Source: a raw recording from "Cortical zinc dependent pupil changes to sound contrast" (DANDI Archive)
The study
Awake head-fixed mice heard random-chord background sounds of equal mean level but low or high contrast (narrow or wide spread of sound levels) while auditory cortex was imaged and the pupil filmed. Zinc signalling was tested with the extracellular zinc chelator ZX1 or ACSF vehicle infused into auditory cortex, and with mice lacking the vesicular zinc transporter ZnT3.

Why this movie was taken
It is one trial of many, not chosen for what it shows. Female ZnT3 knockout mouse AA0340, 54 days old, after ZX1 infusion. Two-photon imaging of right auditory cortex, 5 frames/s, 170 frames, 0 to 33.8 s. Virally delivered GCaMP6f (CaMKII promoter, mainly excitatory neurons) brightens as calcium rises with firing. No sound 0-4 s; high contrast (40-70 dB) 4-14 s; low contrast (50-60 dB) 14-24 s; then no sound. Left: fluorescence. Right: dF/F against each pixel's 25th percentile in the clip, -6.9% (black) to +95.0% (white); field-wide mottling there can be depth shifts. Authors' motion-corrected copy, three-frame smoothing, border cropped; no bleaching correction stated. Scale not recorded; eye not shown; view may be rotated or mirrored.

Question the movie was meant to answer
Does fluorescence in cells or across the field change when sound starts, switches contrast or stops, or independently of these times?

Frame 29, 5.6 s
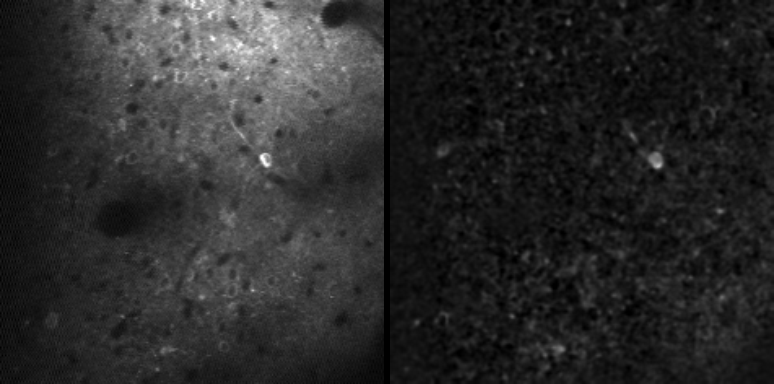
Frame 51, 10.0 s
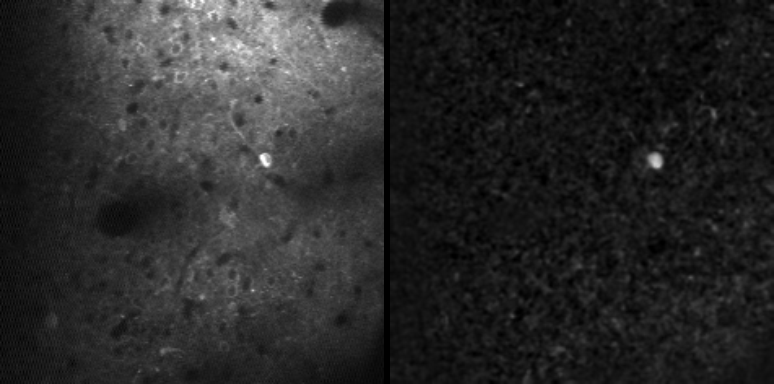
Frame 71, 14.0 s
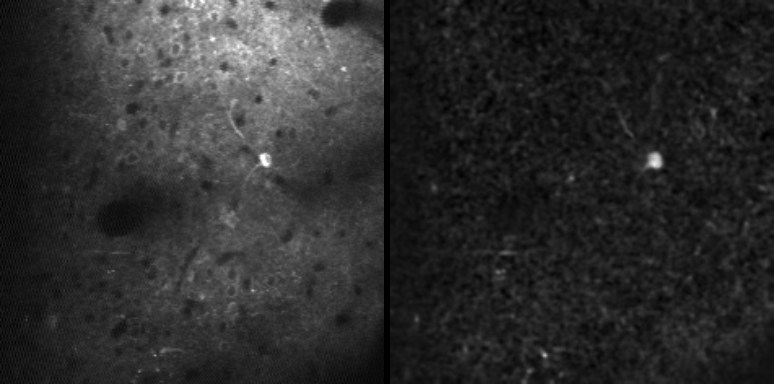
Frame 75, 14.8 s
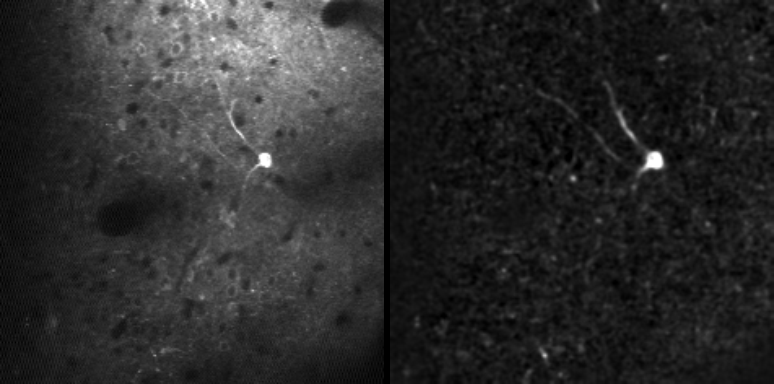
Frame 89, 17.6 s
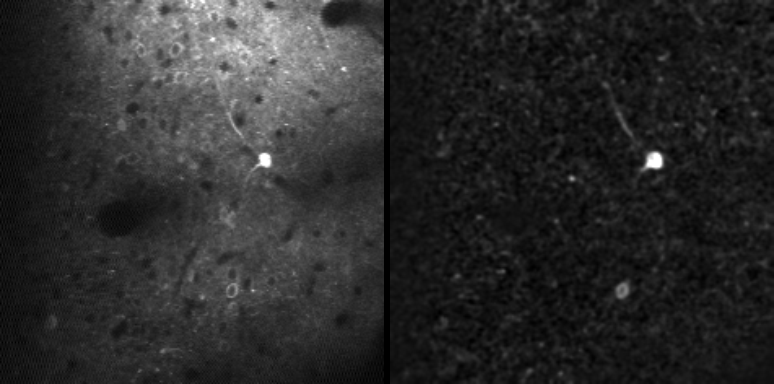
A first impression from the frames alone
One neuron stays calcium-loaded for about 17 s of a 20 s sound while its neighbours are largely quiet. Seen: the soma steps up at sound onset, rises strongly by 5.6 s, holds about 40-70% above baseline through high contrast, reaches the top of the scale after the switch and is near baseline by 25.2-25.4 s. Known: a single GCaMP6f transient would fade within a second or two, and auditory cortex contains both sustained and transient cells. Inference: it may be a sustained sound-driven cell, a cell in a persistent active state, or an over-expressing cell that buffers and clears calcium slowly. Its brightness at rest makes the last option serious.

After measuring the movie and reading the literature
One auditory neuron stays active throughout the sound
In one trial, a single nerve cell in a mouse's hearing cortex brightened around the start of a 20-second sound, jumped when the sound's level range narrowed, and faded near the sound's end; long-lasting signals were also seen in other mice, but none with clean matching changes at all three times.

The deciding test, this same cell in repeat and silent trials, was not available: what follows is one cell in one trial.

The observation holds. The neuron is flat in the four silent seconds, steps up within one or two frames of sound onset, climbs mainly at 5.2-5.8 s and stays about 46% above baseline in high contrast. Its biggest jump falls at the switch to low contrast, when two dendrites brighten too. It ebbs from about 21 s, three seconds before the sound ends, and is near baseline by 25.4-26 s. The elevation lasts about 20-22 s.

Image handling does not create this. The three-frame smoothing can move an onset by one frame; the display clips the peak; and slow depth drift lowers the resting level. None produces a local soma-and-dendrite rise while the neuropil hardly changes. The movie shows the whole trial in a single plane, without projection or trial averaging, but it is one trial excerpted from many.

Slow clearance in an over-filled cell was the first reader's worry. The cell fades with a time constant of about 1.3 s at the end, and loses much of its signal in one second at levels it had held for about eight. Under simple clearance, calcium must keep entering through the plateau. Spikes were not recorded. The near-zero drive after sound end is partly built into the fit and is not counted as support.

Chance remains possible. The alignment is matched by 6 of 170 time shifts, all within a second, but the cell was chosen for its pattern. In other mice, 4 of 5 movies hold a structure raised for at least 10 s and 2 of 5 for at least 15 s; none shows a clean onset, switch and end together, and one was also active in silence. Stimulus-blind long runs end near sound end at 19 of 55 sites, more than the 4.7 expected; 36 do not, starts do not gather at onset, and sites are not independent.

A general preference for low contrast came out against: 2 of 7 long-active structures favour low contrast, 2 high, 3 neither, and 4 favour the later half. No zinc effect is shown; long-elevated cells also occur in a wild-type baseline movie.

The nearest paper opened reports sparse and sustained responses in awake rat auditory cortex; higher gain at low contrast is also known. The source paper could not be read (a check is its record only). The best reading, about 75%, is an ordinary sustained sound response in one strongly active neuron.

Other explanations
1. Spontaneous persistent or burst state overlapping the sound: about 15%. For: one trial; decline before sound end; a long-elevated cell elsewhere was also active in silence, another fired after the sound. Against: changes at onset and at the switch.
2. Slow buffering or clearance as sole cause: about 5%. For: brightest at rest (soma/ring 1.78), slow final decay, central region brightens; clearance might slow at high calcium or indicator saturation. Against: matched-level fast fade, faster dendritic decay, continuing drive even with tau 5 s in 82% of frames; ring-shaped at rest. A contribution to smoothing is likely.
3. Arousal or movement: about 4%. Pupil fell from 103% to about 73% and did not follow the trace (r = -0.13). Body movement was not recorded here, so brief movements are untested.
4. Depth drift, display or field-wide change: about 1%. Ring and field barely change while dendrites brighten.

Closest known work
Nearest opened: PMC2214813 (opened in excerpts; Hromadka 2008): awake rat auditory cortex, fewer than 5% of neurons strongly driven at any instant; transient, delayed and sustained responses. Same: sparse and sustained. Differs: electrical recording, short tones (100 ms in the main examples), no contrast switch. Left as new: only one mouse example on a 20 s scale, with a surge at a switch.
PMC7459331 (opened in excerpts): sparse auditory cells with prolonged high-rate bursts to a trained sound, checked by patch; training needed.
PMC10412650 (opened in excerpts): random chords switching contrast in mice; gain rises slowly after a switch to low contrast.
PMC6230796 (opened in excerpts): 159 of 160 mouse multiunits have smaller receptive-field peaks at high contrast; anaesthetized.
PMC3133688 (opened in excerpts): contrast gain control; cites mean firing tuned to contrast (Barbour and Wang 2003, PMC1868436, tried, not open).
PMC13725235 (opened in excerpts): onset, sustained and offset responses combined in awake mouse neurons.
PMC8060029 (opened in excerpts): GCaMP6 signals against spikes.
PMC10514716 (opened in excerpts): synaptic zinc and AMPA receptors; nothing on this in the passages read.
PMC5876454 (not opened, abstract only): zinc changes sound-response gain.

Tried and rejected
Clipping as cause: rejected, dendrites show the surge. Lateral motion and repeated frames: rejected. Slow clearance alone: unlikely; my earlier statement that a 5 s constant would remove the need for input was too strong, since drive stays positive in 82% of frames. Pupil-linked arousal: not supported. First comparison script stopped on one cell, rerun. Long-run test with silent-frame threshold is biased, so a stimulus-blind version was run; its sites are not independent. General low-contrast preference: came out against. Zinc dependence: not supported, as a wild-type baseline movie also has long-elevated cells, but groups are too small to compare. One wild-type cell ended near 21.4 s and fired again after the sound.

